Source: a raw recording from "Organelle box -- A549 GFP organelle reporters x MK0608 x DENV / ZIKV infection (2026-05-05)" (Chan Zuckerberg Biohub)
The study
Live A549 human lung adenocarcinoma cells, each well with one GFP organelle marker and one mCherry virus reporter, receive the antiviral MK-0608 (blocks viral genome replication) or DMSO vehicle, with or without dengue or Zika virus, and are imaged in 3D every 6 h on a spinning-disk confocal.

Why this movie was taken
It is one of 16 fields of well C3, uninfected with 30 µM MK-0608, a no-virus drug control; uninfected DMSO fields (well C2) are the vehicle comparison. Top left: GFP-TOMM20 (mitochondrial outer membrane), maximum projection that may miss part of the cells' depth. Top right: label-free phase, one plane. Bottom left: mCherry pAL40, a DENV infection sensor; from general knowledge, such sensors sit in the endoplasmic reticulum and enter the nucleus when cut by viral protease. Bottom right: merge, GFP green, mCherry magenta. Four frames, at 0, 6, 12 and 18 h after the first; time of drug addition not given. 0.353 µm per pixel. Gamma 0.7, fixed contrast, bright parts can saturate; no bleaching, drift or focus correction. Cells can move, divide or detach unseen between frames.

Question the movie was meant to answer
Without virus, how do the mitochondria, the sensor's distribution and the cells' number and shape compare over 18 h in MK-0608, and do they differ from vehicle?

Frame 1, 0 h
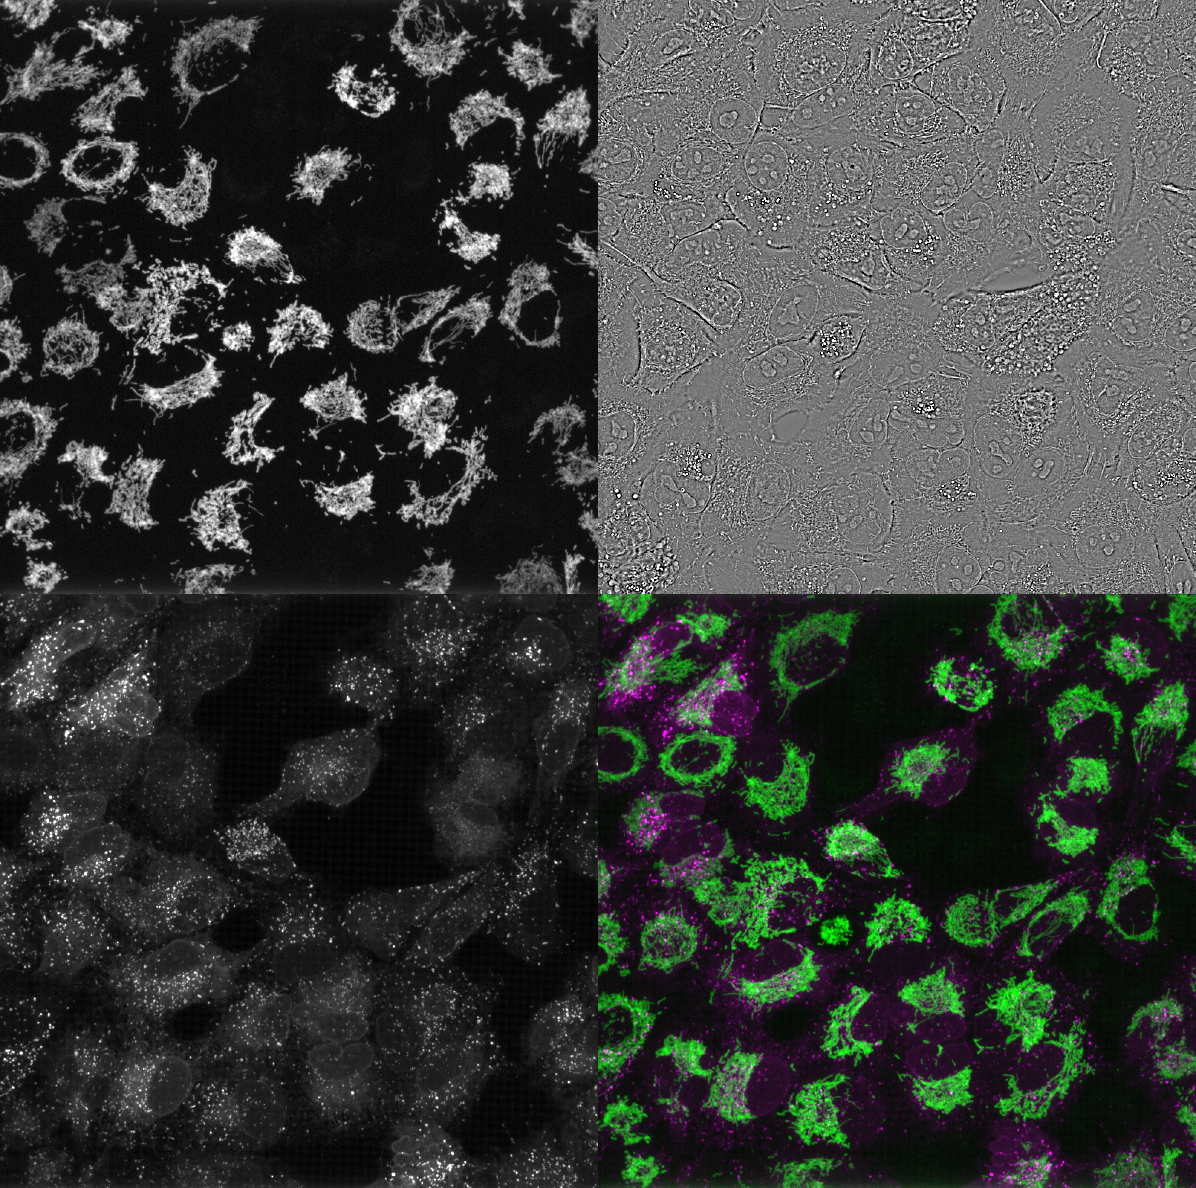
These A549 cells, an epithelial lung cancer line, form a crowded monolayer with nothing to fight: there is no virus here, only the drug. MK-0608 is a nucleoside analogue that cells phosphorylate into a chain terminator for the viral RNA polymerase. Some related 2'-C-methyl nucleotides are also used by the mitochondrial RNA polymerase in other work, so mitochondria are a sensible place to look for toxicity. Cells constantly fuse and divide these organelles, and stress can tip that balance toward fragments, but TOMM20 reports their shape, not their respiration.

Most cells now keep threadlike, interwoven mitochondria packed beside the nucleus as crescents or around it as rings. A few hold shorter pieces, and one small, granular cell has a compact cluster, perhaps rounding or stressed. The sensor varies between cells, as a faint haze with many cytoplasmic puncta, possibly lysosomes, where mCherry resists degradation. Several nuclei show as smooth discs in that haze; without viral protease, this is baseline. Phase shows spread cells with clear nucleoli, some rich in granules or vesicles, including where both reporters look dark, so some cells probably express little of either. Drug exposure before this frame is unknown, so it may not be an untreated state, and vehicle cells are not shown.

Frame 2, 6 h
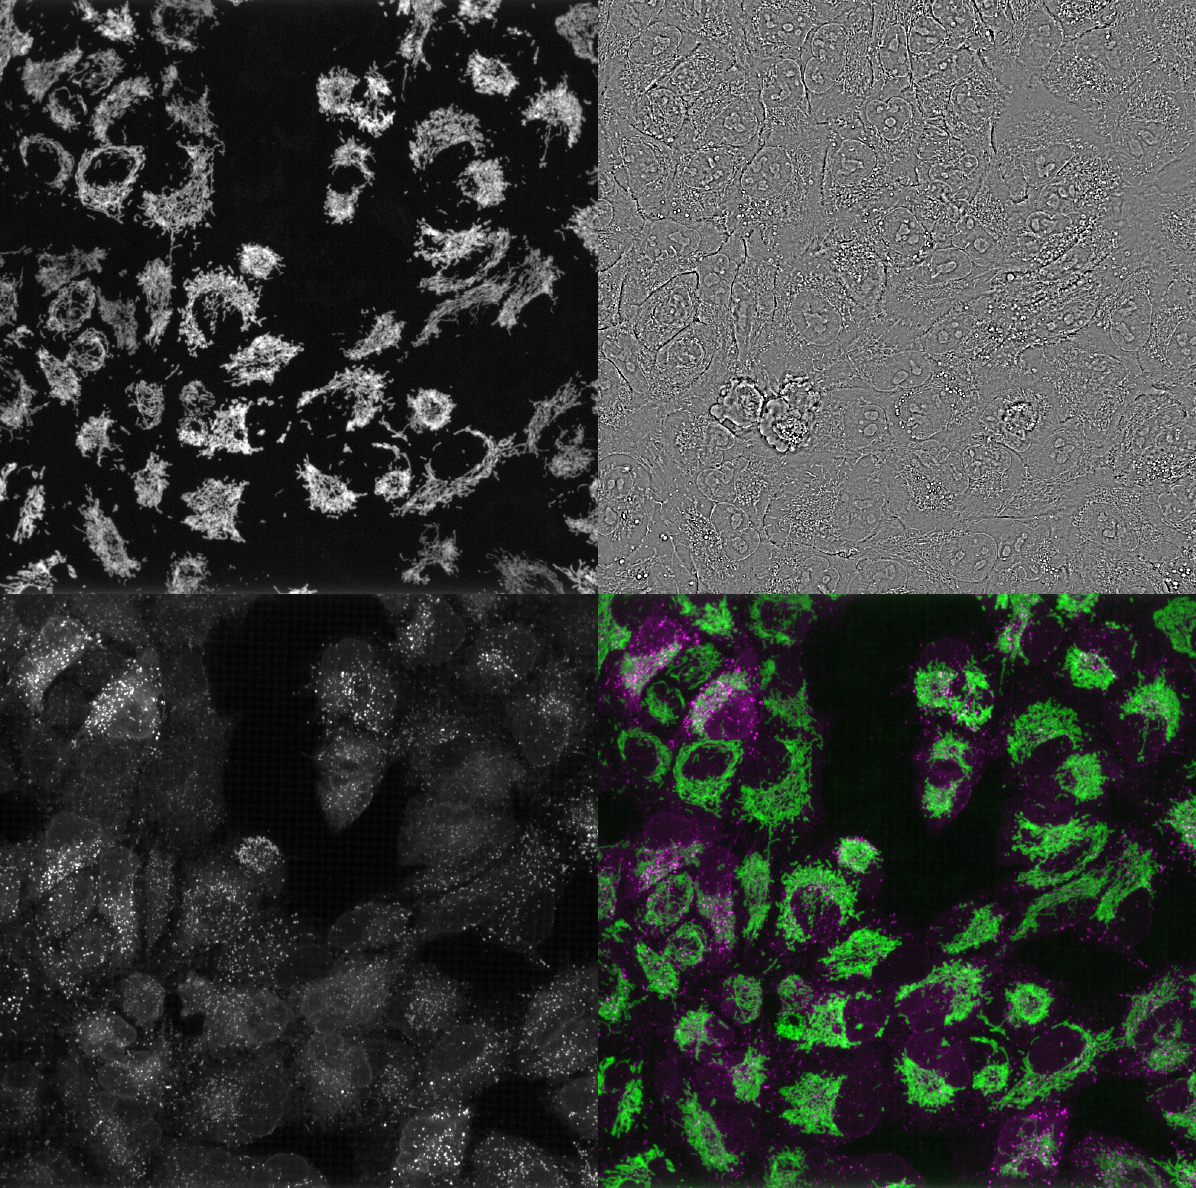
The monolayer keeps rearranging without an obvious mitochondrial collapse. Most cells still hold threadlike networks. One ring around a nucleus is recognisable from 0 h. The elongated, granule-rich cells still carry long, roughly parallel threads, as aligned as they were at 0 h, probably laid along microtubules. This argues against widespread fragmentation so far, though TOMM20 cannot exclude impaired mitochondrial transcription or respiration.

A cluster of cells has rounded up and is blebbing in phase. Two of them look like sisters, each with a sensor haze and a matching loose basket of TOMM20 threads, so they are probably daughters of a recent division, since post-mitotic cells often bleb as they respread. Pressed against them is a third, granule-filled blebbing body that is dark for the sensor and has brighter, denser mitochondria. It resembles the small granular, sensor-dark cell of 0 h, which has left its old position about 40 µm away, so that cell may have moved here and may be dying; the match is a guess.

The sensor remains a haze with puncta, without a clear new nuclear accumulation, as expected without viral protease. Cells visible in phase still occupy its dark regions, supporting uneven expression. Any drug effect still needs the vehicle comparison.

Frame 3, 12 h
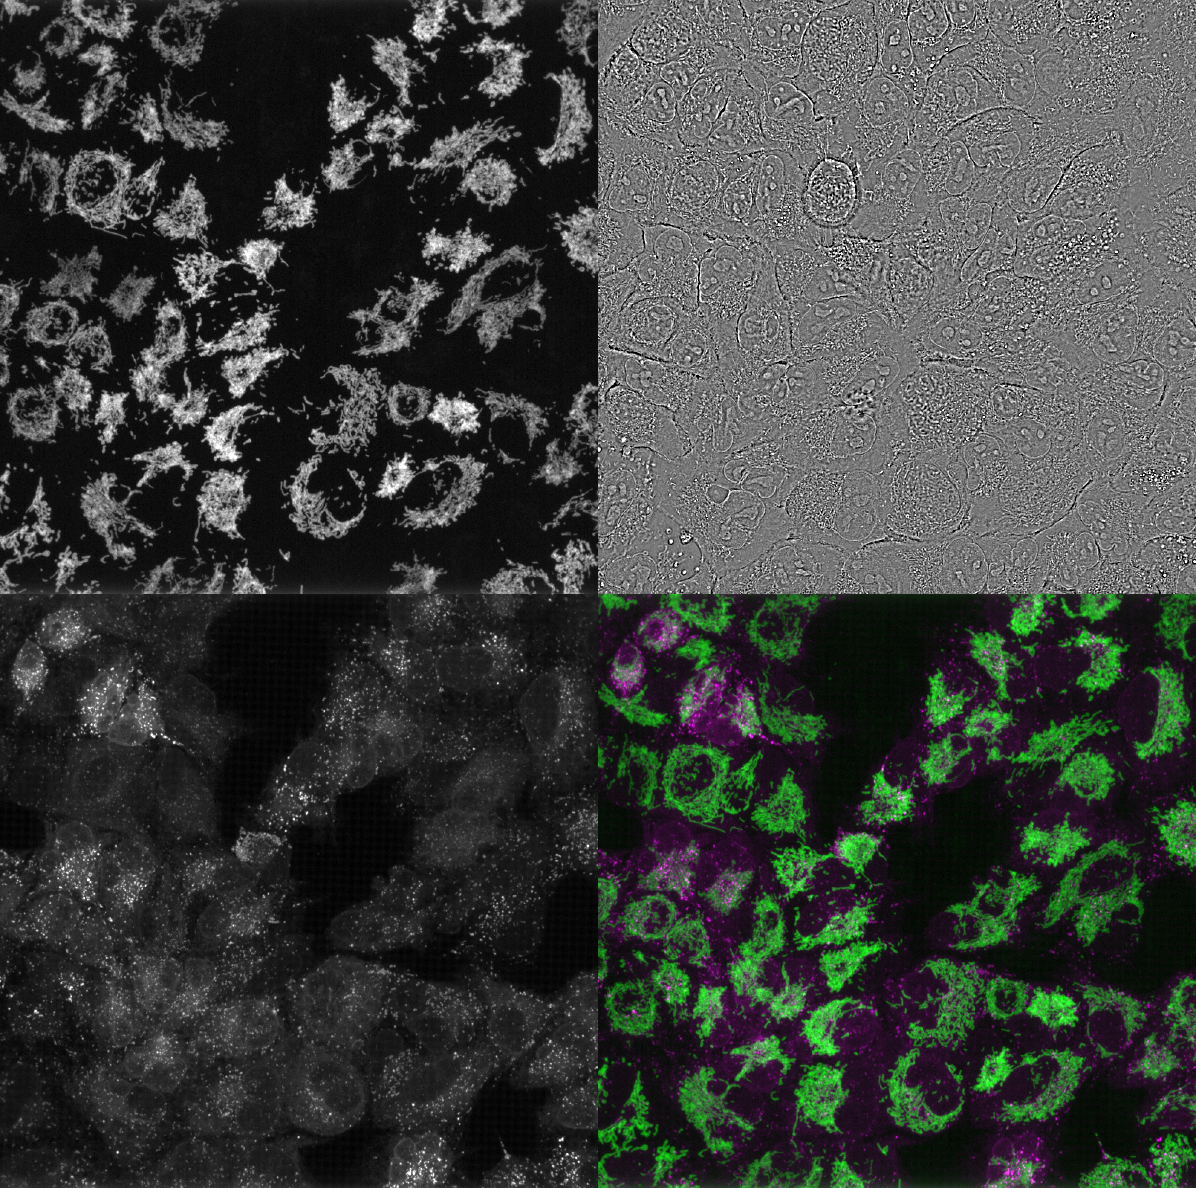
Several cells have divided since 6 h, and the monolayer shows no widespread mitochondrial fragmentation. The clearest case is a pair of neighbours with unusually bright sensor: each was one cell at 0 and 6 h, and each has given way to two smaller, equally bright cells side by side. Their rare brightness works as a natural lineage mark, and both presumed daughters inherit dense puncta.

More divisions may be starting. The ring of TOMM20 threads seen since 0 h persists, but its nucleus has lost the distinct nucleoli it had at 6 h and looks granular. Two large cells lower in the field, whose networks curve around nucleus-sized gaps, also lack clear nucleoli. Chromosomes condensing before mitosis could explain this, though one phase plane may simply miss nucleoli. Elsewhere a cell has rounded up with a smooth edge where both reporters are dark, as cells do in mitosis, though no chromosomes are resolved.

The blebbing cluster is gone and spread cells with intact networks lie around its old site, which favours daughters that respread. A small dark cluster in phase nearby may be what remains of its granule-filled member. Beside the rounded cell, sensor-bearing cells have extended to meet a compact, puncta-rich cell that has held its place since 0 h. The sensor remains haze and puncta, without clear nuclear accumulation.

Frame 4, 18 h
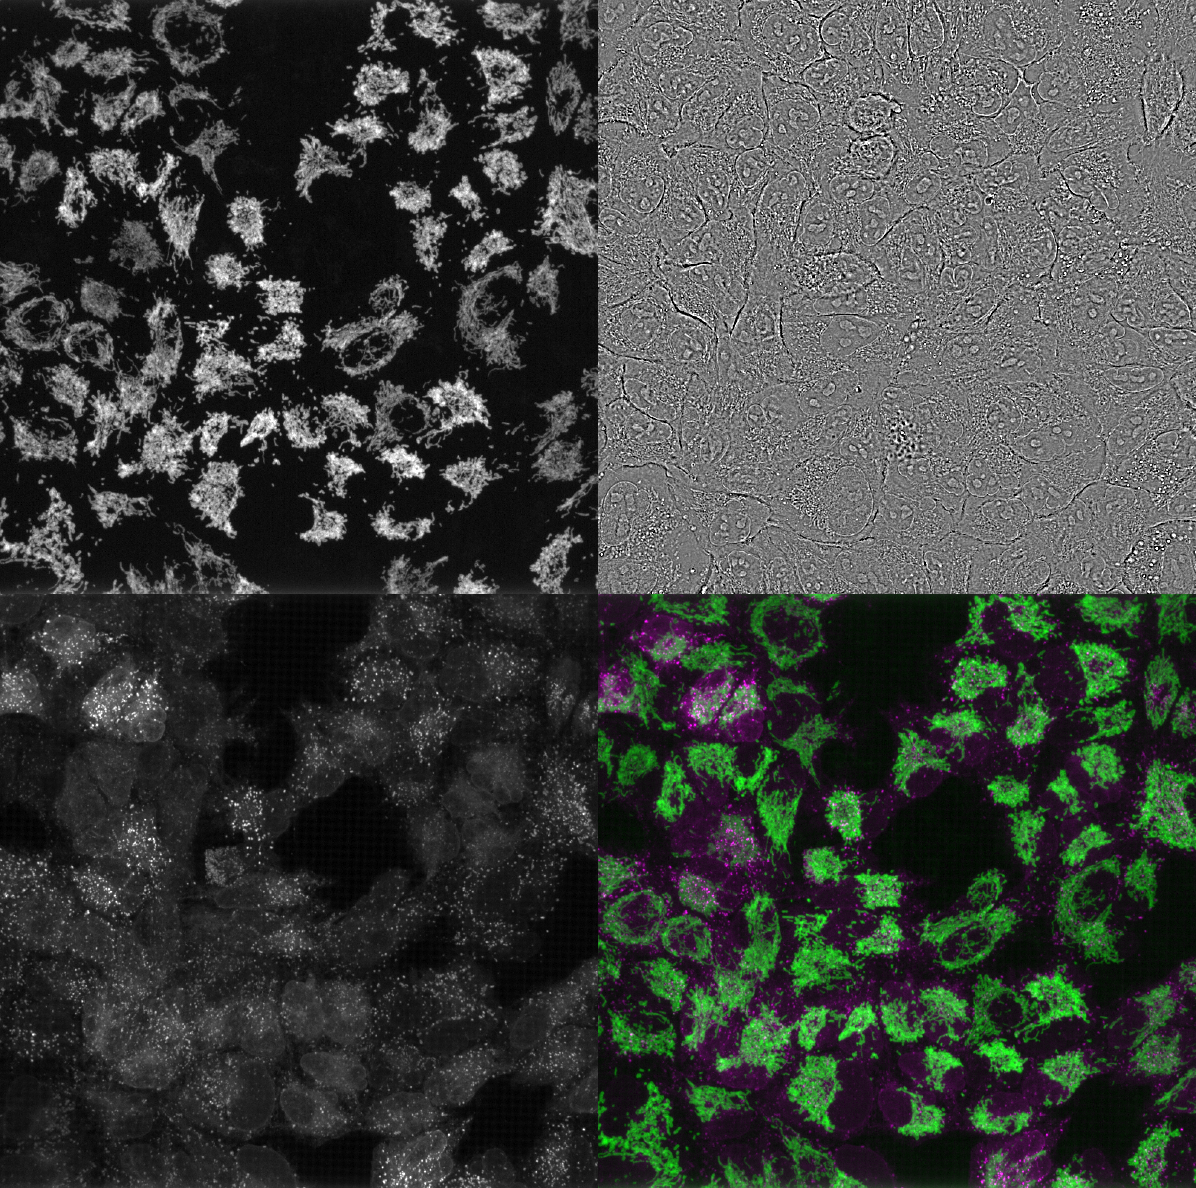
The monolayer is growing denser by division. Nuclei visible in phase number roughly 105, against roughly 65 at 0 h, although lobed nuclei make that count approximate. Where the cell with the persistent TOMM20 ring sat at 12 h with a granular nucleus, two pale-sensor cells now face each other, each with its own nucleus and compact network. Lower in the field, the two large cells that lacked nucleoli have been replaced by several smaller cells of similar sensor brightness. Division is the likeliest reading of both, though migration between frames is not excluded.

Two compact, rounded cells dark for both reporters lie side by side about 24 µm from where a cell had rounded at 12 h. They look like fresh daughters, but probably not of that cell: mitosis averages about 45 min across several cell lines (PMC5077699), so its daughters should have respread by now unless it was held in mitosis.

Threadlike mitochondria persist, including in the elongated cell, whose network still curves around its nucleus. More cells carry dense clusters of short tubules, notably two neighbours in mid-field, but similarly compact cells already existed at 0 h, so smaller cells packing the same organelle into less space is a sufficient explanation; mild drug stress is not excluded. A dark cluster in phase, larger and looser, lies about 20 µm from the one at 12 h and may be drifting debris. The sensor is still haze and puncta without clear nuclear accumulation.

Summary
These A549 cells form a motile monolayer that keeps dividing in MK-0608 without virus. A nucleotide analogue like this could harm cells through the mitochondrial RNA polymerase, and TOMM20 would show that only if mitochondrial shape changed. At 0 h most networks are threadlike, packed as crescents or rings around nuclei. At 6 h a cluster of cells is rounded and blebbing, two of them probably new daughters and a third granule-filled. By 12 h the cluster is gone, two cells with unusually bright sensor have each become a pair, a reporter-dark cell has rounded up, and a ring-network cell and two large cells lack clear nucleoli, as before mitosis. At 18 h smaller cells occupy the sites of those three, and two compact reporter-dark cells lie side by side, probably a separate, recent division. Many networks are smaller and denser, as division and crowding would produce. The sensor stays a haze with cytoplasmic puncta, without clear nuclear accumulation, as expected without viral protease.

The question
The movie and its comparison fields answer partly. In MK-0608, threadlike mitochondria persist in all frames. The share of free tubule ends stays flat (0.080 to 0.082 per unit of network length), and local thread alignment falls only slightly (0.44 to 0.42). Three vehicle fields show the same small fall (0.43–0.45 to 0.40–0.43), as do two more drug fields, so the drift toward compact networks is not specific to the drug. Phase nuclei rise from roughly 65 to roughly 105, counted by eye. The area covered by TOMM20 grows 25–28% in three drug fields and 20–49% in three vehicle fields. Vehicle fields start sparser, with open gaps, which could itself favour growth. Rounded cells occur with vehicle too. The sensor is haze and puncta in both, and here its nuclear haze stays about 0.9 of the surrounding haze. No gross drug effect is seen, but one well per condition, unequal density and an unknown time of drug addition leave a small cost open. TOMM20 does not report respiration.

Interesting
1. Cells dark for both reporters form a patch in all frames, which sensor-bearing cells cross by 12 h. This could be a clone that silenced or lost both transgenes. The patch is clear; the cause is a guess. A cell rounds there at 12 h and a compact pair lies there at 18 h. If they are one lineage, mitosis was slow, since it averages about 45 min in several lines (PMC5077699). Faster imaging would settle that; sorting dark cells and PCR for both transgenes would test the clone.

2. Some cells are crowded with granules in phase, strikingly two large neighbours at 0 h, and granule-rich cells remain there later. They may hold lipid droplets, lysosomes or surfactant-storing lamellar bodies, which A549 cells can make. Vehicle fields contain such cells too, so the drug is not needed to make them. The granules are certain, their identity is not. Lipid and lysosome dyes would decide.

3. Sensor brightness and puncta density appear to be inherited: two bright cells each gave way to a pair of bright cells between 6 and 12 h, and bright cells remain there at 18 h. This suggests stable clonal expression, with puncta perhaps marking lysosomes, where mCherry is known to persist (PMC3931630). I am fairly sure of the divisions and guessing at the cause of the puncta. A LAMP1 marker and lysosomal protease inhibition would test it.

